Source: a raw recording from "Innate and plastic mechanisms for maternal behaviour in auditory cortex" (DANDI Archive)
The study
Isolated mouse pups emit ultrasonic distress calls, and virgin females can learn to retrieve pups while co-housed with a mother and litter. The authors imaged excitatory or inhibitory neurons in auditory cortex of female mice during pure tones, recorded pup calls and calls made faster or slower, to ask how much sensitivity to calls is innate and how experience and oxytocin shape it.

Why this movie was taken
It is one of many recordings in the collection, here of responses to pure tones in half-octave steps. It shows excitatory neurons in vivo in a C57BL/6 female whose pup experience is not stated. Two-photon imaging, one grey panel; a cell brightens as its calcium rises with firing. The indicator is not named. Sound times and scale are not recorded. About 3.9 frames per s; the clip runs 0 to 58.62 s, from raw frames 726-959 of 1450, so it is a mid-recording excerpt. A running mean of 5 frames (1.3 s) and slight spatial smoothing blur brief events; fine flicker is photon noise. Contrast is fixed; motion and bleaching are uncorrected; the view may be rotated or mirrored.

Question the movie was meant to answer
Do excitatory neurons in this field change their calcium signal while tones are played, and if so which cells and when?

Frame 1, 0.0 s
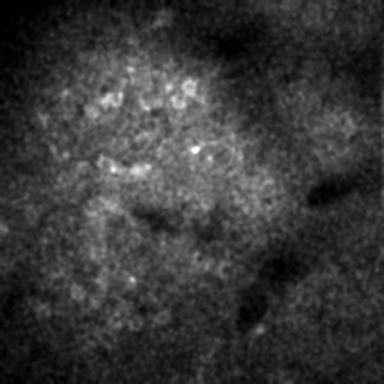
The field holds excitatory neurons of auditory cortex, probably layer 2/3 pyramidal cells, embedded in a neuropil of dendrites and axons. Sound reaches such cells through thalamic and cortical synapses. When they spike, voltage-gated channels admit calcium, which binds the indicator and brightens the cell; the signal then fades as calcium is pumped out, usually over a second or so. In other mouse auditory cortex recordings, neighbouring cells often prefer different frequencies and respond unreliably, so half-octave tones should recruit sparse, scattered cells, each only on some presentations.

At this moment about a dozen somata or parts of somata stand out, clustered in the best-labelled patch. Several are rings with dim centres, as expected when the indicator fills cytoplasm but is kept out of the nucleus, which suggests these cells are not overfilled. A small, very bright spot gives off a thin process and may be a dendrite or a small part of a cell crossing the focal plane. The diffuse glow between cells is neuropil, and the elongated dark gaps are probably blood vessels, which hold no indicator and shadow tissue below.

One frame cannot separate recent firing from high expression or resting calcium. The bright cells are therefore candidates, and only a rise and fall against their own baseline will show activity.

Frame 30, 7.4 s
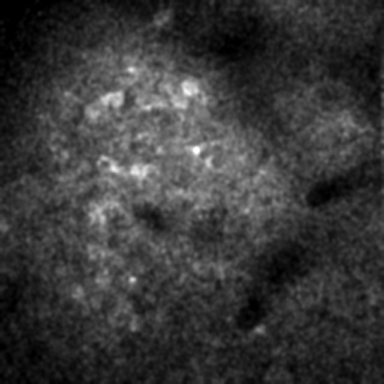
A few scattered neurons fire together almost at once, then fall quiet. The compact cell beside the bright upper soma, a cell at the far edge of the patch and a round cell at the far lower edge all brighten within the first second, the last two by well over half above their later quiet level, and all three fade over the next second or two. A burst of spikes followed by calcium clearance fits that time course, and three cells so far apart rising together suggests shared input. A tone is possible, but so is spontaneous activity, since no sound time is known.

For the rest of this stretch no cell gives another clear transient. The upper soma, the bright pair and the very bright spot stay bright, which probably reflects indicator content or resting calcium, though steady firing is not excluded; the spot sits at the display's ceiling, so small changes there would not show. The upper soma seems to fill in at 7.4 s, but its signal is nearly steady and photon noise alone can blur a ring that much, so this is not evidence of firing.

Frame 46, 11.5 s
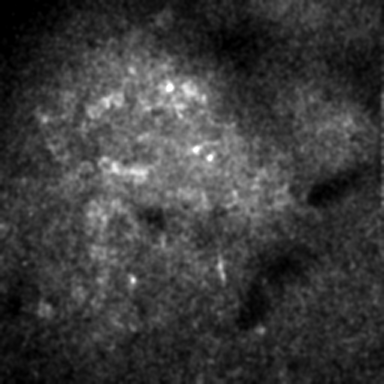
Single neurons now fire at different moments. A small crescent-shaped cell at the edge of the labelled patch, beside a large vessel, brightens by nearly half at 8.2 to 9 s and is back in the neuropil glow by 9.5 s, while its neighbours hold steady. That suits a short burst of spikes followed by calcium clearance. The compact cell beside the upper soma also loads with calcium from about 7 s, peaks near 9 s and stays raised, while the upper soma hardly changes, so the rise belongs to the compact cell and not to the tissue.

At 11.3 to 11.5 s activity widens abruptly. A second spot flares next to the constant bright one, and a thin process lower in the field, probably a dendrite, lights up at the same moment. The round and far-edge cells begin to rise again as the neuropil starts to brighten. Simultaneous onset in separate structures suggests a common input to several neurons, or two branches of one active cell. Without sound times, none of these episodes can be tied to a tone.

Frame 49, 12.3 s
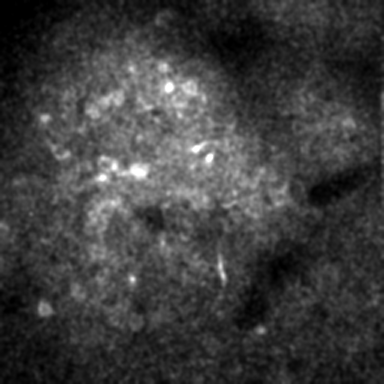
Several excitatory neurons now fire together, the broadest activation so far. Around 12 s the second spot, the thin lower process, the elongated soma of the bright pair, the compact cell, a small round cell near the top of the patch, the far-edge cell and the round lower cell all brighten within about a second. The three small cells at the top and edges reach roughly double their quiet level. The neuropil around them rises by about a tenth, as expected when many dendrites and axons carry calcium at once; in visual cortex, neuropil responses are shared across wide areas (PMC5519560). A compact spot below the ring-shaped partner joins slightly later, from 11.8 s, so recruitment is staggered.

The field moves only slightly, and the upper soma and the neighbouring cluster gain almost nothing, so movement is a poor explanation for brightening confined to particular cells. A tone could drive such a group, but spontaneous activity or a change in arousal could too.

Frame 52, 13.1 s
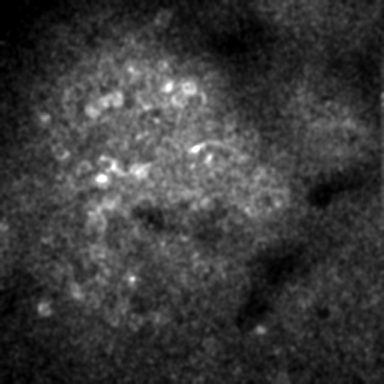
The shared activation begins to decay, cell by cell, as calcium is cleared. From 12.5 s the small round cell near the top and the second spot dim, the thin lower process is nearly gone by 12.8 s, and the elongated soma has fallen well below its peak by 13.1 s. The neuropil drops back over the same half second. The compact and round lower cells fall more slowly, which may reflect continued firing or more calcium to clear. A structure that brightened and faded by moving through focus should take its neighbours with it, yet the upper cluster and the upper soma hold nearly the same signal.

The compact spot below the ring-shaped partner behaves differently: it is still rising and reaches its peak near 13.1 s, when others are already falling. Its neuron, or the dendrite it belongs to, was therefore recruited about half a second later than the first group. The dim centres of the neighbouring rings are unchanged beyond photon noise, so this is probably a cell firing rather than tissue settling to another depth.

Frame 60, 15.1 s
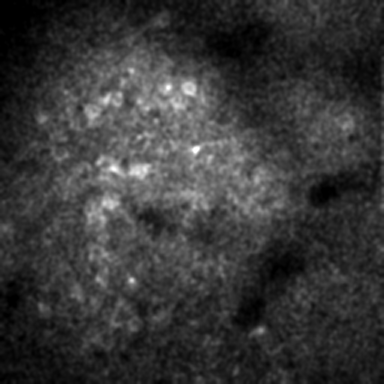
The spot below the ring-shaped partner finishes a clear calcium transient. It is bright at 13.3 s, half-way down by 14.3 s and nearly back in the neuropil glow by 15.1 s. It was above half height for some 2.5 s in all. The ring beside it keeps its signal, so a burst of spikes followed by clearance is now the likelier reading, though a small depth change cannot be fully excluded.

The elongated soma brightens a second time, peaking near 14.1 s, about two seconds after its first peak, and dims by 15 s. Two bursts from one neuron would do this. The crescent-shaped cell beside the vessel also rises again at 13.3 to 14.2 s, a repeat of its event near 8.5 s. A small patch of labelled tissue below the bright pair brightens briefly near 14.6 s. The neuropil shows a second, smaller rise at the same time. Activity is therefore passing to partly different cells, as if a second input followed the first, but whether either was a tone is unknown.

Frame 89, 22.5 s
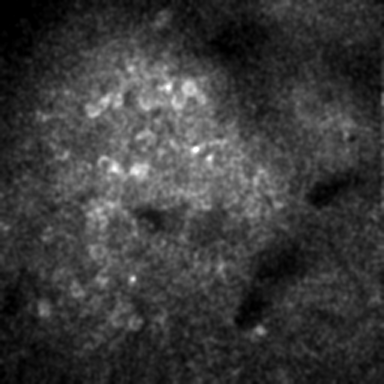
The neurons are mostly quiet for five seconds, then a small group becomes active again. The compact cell beside the upper soma fades from about 16 s, nearly merges with the neuropil at 20 s and is bright again by 22.3 s. The round lower cell, the far-edge cell and the small round cell near the top follow a similar course, lowest near 20 s and raised by 22.3 s, the round cell by nearly three quarters above its quiet level. The second spot near the constant one brightens too. Cells so widely separated rising together point to common drive rather than to one cell's chance burst.

Movement explains this poorly. The tissue hardly shifts here, and the upper soma, the ring of the bright pair and the upper cluster keep steady signals. The faint soma between the upper cluster and the bright pair seems to change from ring to streak, but it is so dim that photon noise alone could redraw it. A shared tone response is possible but cannot be assigned.

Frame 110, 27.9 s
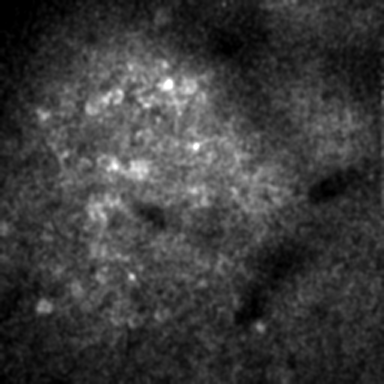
The same scattered group fires again, now for longer. The compact cell beside the upper soma dims by 24 s, climbs to be one of the brightest cells by 25.1 s and stays high to 27.9 s. The far-edge cell rises with it, to nearly double its quiet level, and the small round cell near the top joins. The upper soma right beside the compact cell does not brighten, so the rise is a calcium change in particular cells. Three seconds outlasts a usual single response; repeated firing is likely, and the far-edge cell dips near 27 s before rising again, as two bursts would.

The round lower cell takes part late, still near its quiet level at 25 s but climbing steeply by 27.9 s. Members of the group thus share their timing only loosely. The field begins to slide sideways from about 27 s, so small outline changes at the end of this stretch may be movement, but a slide does not double a cell's signal. Sparse, shared activity is the best description.

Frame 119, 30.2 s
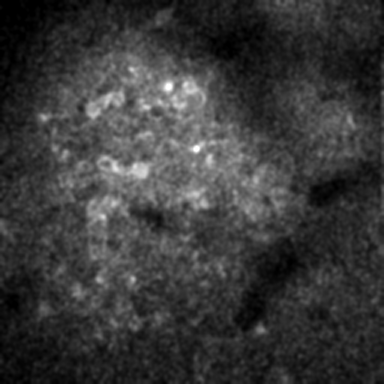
A second broad activation passes through the field. The crescent-shaped cell beside the vessel gives its largest transient yet, over four fifths above its quiet level, up from 28.2 s and gone by 29.9 s. This is the same cell that rose near 8.5 and 14 s, so it fires repeatedly. The round lower cell and the small round cell near the top peak near 28.4 s and fall within about a second, while the far-edge cell decays more slowly. The second spot and the thin lower process brighten together at 28.4 to 29.4 s, as they did near 12 s; the two may be dendrites of one neuron or of two neurons with common input. The neuropil rises by a few per cent.

The field slides by about a seventh of a soma's width near 28 s and then returns. These rises persist when the cells are followed through that slide, and the upper soma stays level, so movement is not their main cause. A body movement may nevertheless accompany the activity. The compact cell stays bright throughout, probably firing on.

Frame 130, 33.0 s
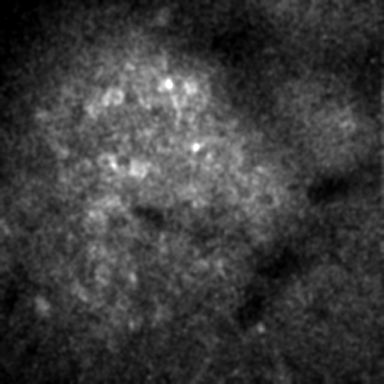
The active group quietens and then starts up again. The far-edge cell loses about a third of its signal by 32 s, the round lower cell returns to its quiet level, and the compact cell beside the upper soma dims to its lowest for seven seconds. All three, with the small round cell near the top, are rising by 33.0 s. Calcium clearance followed by a new round of spikes explains the fall and return in separate cells; the upper soma's signal hardly changes over the same time, and its apparent opening and closing is within photon noise.

A small group beside the smaller vessel, raised at 30 to 31 s, fades by 32.3 s, another possible single-cell decay.

From 32.5 s the tissue does move. The field slides sideways, the constant spot's process begins to fade and a thin neurite shows below the upper soma, changes that calcium alone would not make. A small depth shift is therefore likely at the end, and outlines in those last frames deserve less trust than the brightness of whole cells.

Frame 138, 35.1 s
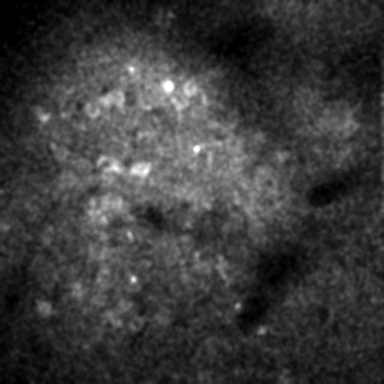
The shared activity peaks again while the tissue moves, so firing and movement have to be separated. The compact cell, not the upper soma beside it, becomes the large bright disc and reaches the display's ceiling near 34 s. The round lower cell and the small round cell near the top peak near 33.8 s, and the crescent-shaped cell rises by about a third. A soma in the lower part of the patch, silent until now, brightens by more than half at 34 to 35 s. The neuropil is raised by nearly a tenth. By 35.1 s most have fallen, as calcium clearance would allow.

The field slides by about a fifth of a soma's width at 33.8 s and is back by 35 s. The constant spot loses its process meanwhile and a neurite below the upper soma sharpens, so some change in depth is real. Even so, the upper soma stays level or slightly dim while chosen cells nearly double. Firing probably accounts for most of their gain, perhaps with a body movement at the same moment.

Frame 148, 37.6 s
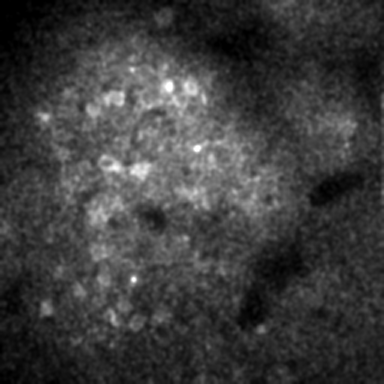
The group settles into sustained activity as the tissue comes to rest. The compact cell beside the upper soma declines a little from its peak by 36 s but stays far above its quiet level, and the far-edge cell and round lower cell also remain raised. Calcium clears within a second or two after a burst, so levels held this long imply repeated firing. The upper soma only recovers its usual signal after the movement.

The thin arched rim beside the upper soma brightens by nearly a third near 36.9 s and dims again by 37.6 s, a brief event that may be a neighbouring cell or a dendrite firing. In the lower part of the patch the soma that rose near 34 s brightens again from about 37 s, and the far-edge cell climbs with it. The steady rings of the bright pair and the cup-shaped cell show no change beyond photon noise, so no new focal plane is needed. Cells thus switch on at different times within one longer active period.

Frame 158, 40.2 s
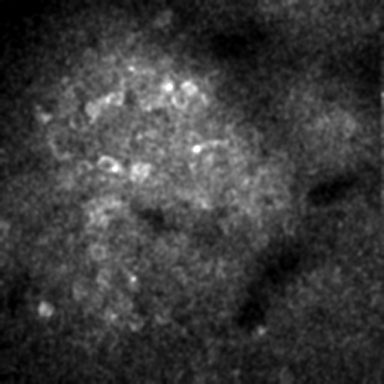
Active neurons hand over while the overall activity continues. The far-edge cell reaches its highest level of the recording so far at 38.4 s, more than double its quiet state, and falls back by 40 s. As it falls, the round cell at the far lower edge climbs from 38.5 s and is high at 40.2 s. The two rose together in earlier episodes, so this looks like loosely coupled firing rather than a fixed sequence. The soma in the lower part of the patch, which began to rise near 37 s, peaks at 38.4 s and stays bright, at nearly double its usual signal. These are filled cells brightening in place, as calcium entry during spiking would make them.

The compact cell beside the upper soma stays strongly raised throughout, with only small dips, so its apparent shrinking near 39 s is not the end of its activity. The cup-shaped cell and the bright pair are steady within photon noise. The tissue scarcely moves here. Repeated tones, a spontaneous active state or raised arousal could each sustain such activity.

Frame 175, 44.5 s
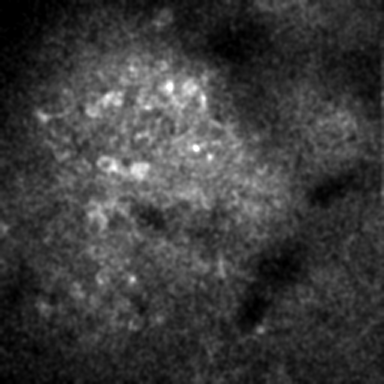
The round cell at the far lower edge decays slowly, as a neuron ending a run of spikes would. It holds its peak to about 41.5 s, dims by 43 s and is much weaker by 44.5 s, while the upper soma and the ring of the bright pair keep their signals. A decay of three seconds is longer than a single burst needs, so its firing probably tapered off. The active soma in the lower patch falls earlier, by about 41 s. The compact cell stays raised.

A neurite reaching from the far-edge cell doubles in brightness at 42.2 to 43.8 s and fades, with the cell body only slightly brighter. Calcium entering that dendrite could do this, and a small spot in the patch brightens over exactly the same time; a slight change in focus is the alternative for the neurite.

By 44.5 s a new shared rise is under way: the second spot, the thin lower process, the small round cell near the top and the arched rim beside the upper soma all brighten. The spot and process rose together near 12 and 29 s too, which suggests linked activity.

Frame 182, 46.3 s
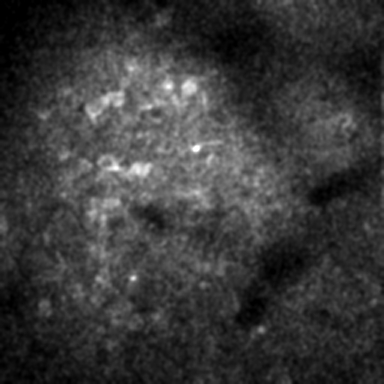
The shared rise ends and the long active period begins to close. The arched rim beside the upper soma falls from its peak at 44.8 s to its usual level by 46 s, the second spot loses most of its extra signal, and the small round cell near the top and the far-edge cell both fade. Calcium clearance after spiking explains a fall in several separate cells over about a second. The upper soma's signal is steady meanwhile, and neighbouring rings do not dim with them.

The compact cell beside the upper soma follows last: still very bright at 45.3 s, it is dimming by 46.3 s. After more than ten seconds of raised calcium, this looks like the end of sustained firing. The upper soma looks more like a disc here, but its brightness does not change beyond photon noise, so it gives little evidence of a shift in depth. The field slips sideways by only a small fraction of a soma's width near 46 s. Whatever drove the group, sound or internal state, has probably weakened.

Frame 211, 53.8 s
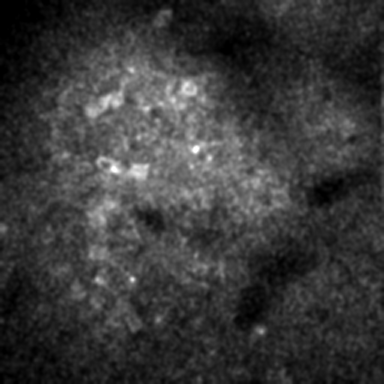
The active group falls silent and stays so for about six seconds. The compact cell beside the upper soma fades quickly to 47.6 s and is lost in the neuropil, and the far-edge cell, the round lower cell and the small round cell near the top sink over the same two seconds to their lowest levels since the start or below. Loss of drive followed by calcium clearance explains why widely spaced cells go dim together while others do not: the upper soma, the bright pair and the constant spot's process keep their signals, and the tissue stays nearly in place. Movement into another focal plane would not select just these cells.

The neuropil is near its quiet level too, so the whole local network is less active. If tones were played here, they recruited no clear group. The elongated soma and its ring-shaped partner seem to change outline, but their faint shape changes are no larger than photon noise would give. The elongated soma is just beginning to brighten by 53.8 s.

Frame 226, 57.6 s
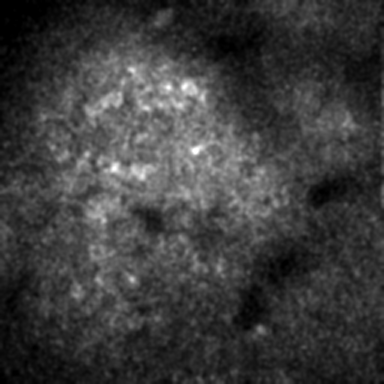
Activity returns after the quiet spell, in two steps. The elongated soma of the bright pair brightens by more than a quarter at 54.2 to 55 s and falls by 55.8 s, while the crescent-shaped cell beside the vessel rises and falls with it and the neuropil gains several per cent. The same two cells were both active at 13.3 to 14.2 s. A short burst in both, perhaps from common input, fits well, since the ring-shaped partner gains little and keeps its outline.

The compact cell follows, reaching its height at 55.3 to 56.3 s along with smaller rises in the small round and far-edge cells. It loses part of that gain by 56.8 s and is rising again at 57.6 s, as two bursts with clearance between them would give. The small round cell near the top rises again as well.

By 57.6 s a small spot beside the ring-shaped partner, on the side away from the elongated soma, has brightened abruptly, and the neuropil is rising: another shared activation is beginning, cause unknown.

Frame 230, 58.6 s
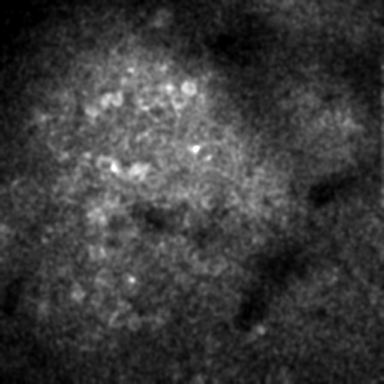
The excerpt ends during another shared activation. The small spot beside the ring-shaped partner peaks at 58.4 s at well over double its earlier signal, with a faint process leading from it, so it may be a dendrite or a small cell just joining. The compact cell, the small round cell near the top, the far-edge cell and the round lower cell rise together, and the neuropil gains several per cent before starting to fall. Calcium entry during spiking in many cells and fibres explains this better than movement, since the upper soma, the cup-shaped cell and the ring of the bright pair hardly change. The spot and compact cell are falling by 58.6 s.

Over the whole excerpt, about ten cells or processes give transients against steady neighbours, and four widely spaced cells rise and fall together again and again. Their firing is therefore probable, although small changes in depth cannot be excluded, especially near 33 to 35 s. Whether tones drove any of it cannot be decided without sound times.

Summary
Excitatory neurons in auditory cortex receive sound-driven input through thalamic and cortical synapses. Their spikes admit calcium, which the indicator reports as a rise followed by a slower decay. Most labelled somata here keep a steady signal for 58.6 s, with rings around dim nuclei, but about ten cells or processes brighten and fade against them. The spot below the ring-shaped partner nearly doubles once, at about 12 to 14 s. The crescent-shaped cell beside the vessel rises near 8.5, 14, 29, 34 and 54.5 s, and the elongated soma near 12, 14 and 54.5 s.

Four widely spaced cells (the compact cell, the small round cell near the top, the far-edge cell and the round lower cell) rise and fall together, with pairwise correlations of 0.7 to 0.9. They are active in the first second, near 12, 22 and 25 to 30 s, and for most of 33 to 46 s, then almost silent to about 54 s. The neuropil joins the broadest events, most clearly at 12 s, when it gains about a tenth.

Movement is a smaller part of the story. The field shifts by well under a tenth of a soma's width except near 28 s and 33 to 35 s. Ring-to-disc changes in steady cells are no larger than photon noise would give.

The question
Calcium very probably does change in particular neurons while the tone recording runs, and the cells and times above answer which and when. Brightening is confined to chosen cells while close neighbours stay level, and several of the same cells are active in another recording of this field, made with 11 kHz trains. Small depth changes remain possible, especially at 33 to 35 s.

Whether tones caused these events is not shown. Groups of cells do rise together, which common sound input would produce, but the events follow no clear regular rhythm here and sound times are missing. Spontaneous activity, arousal and body movement are alternatives. Very brief or weak responses could be hidden by averaging and noise.

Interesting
1. Four distant cells share activity, including some ten seconds of nearly continuous high calcium and six seconds near silence. They may receive common input, or follow arousal. In awake mice, spontaneous activity in auditory cortex is organised into correlated groups (PMC6968873). The coupling is clear and also appears in the other recording; its cause is not. Pupil and whisker recording with silent trials would test it.

2. The second spot and the thin lower process brighten together near 12, 29 and 44.5 s, and more strongly correlated in the other recording of this field (0.76 against 0.57 here). They may be dendrites of one neuron, or of two with common input. Linked activity is fairly secure, a shared parent cell is a guess. Tracing the process through a volume would tell.

3. Broad activations near 28 and 34 s coincide with the two largest sideways shifts of the tissue. Mice make small whole-body twitches that some auditory cortical neurons follow, and tones can trigger them (PMC13326863). Movement may thus accompany real firing instead of merely imitating it. Confidence is low with two cases; a motion camera and a calcium-independent fluorophore would separate these.

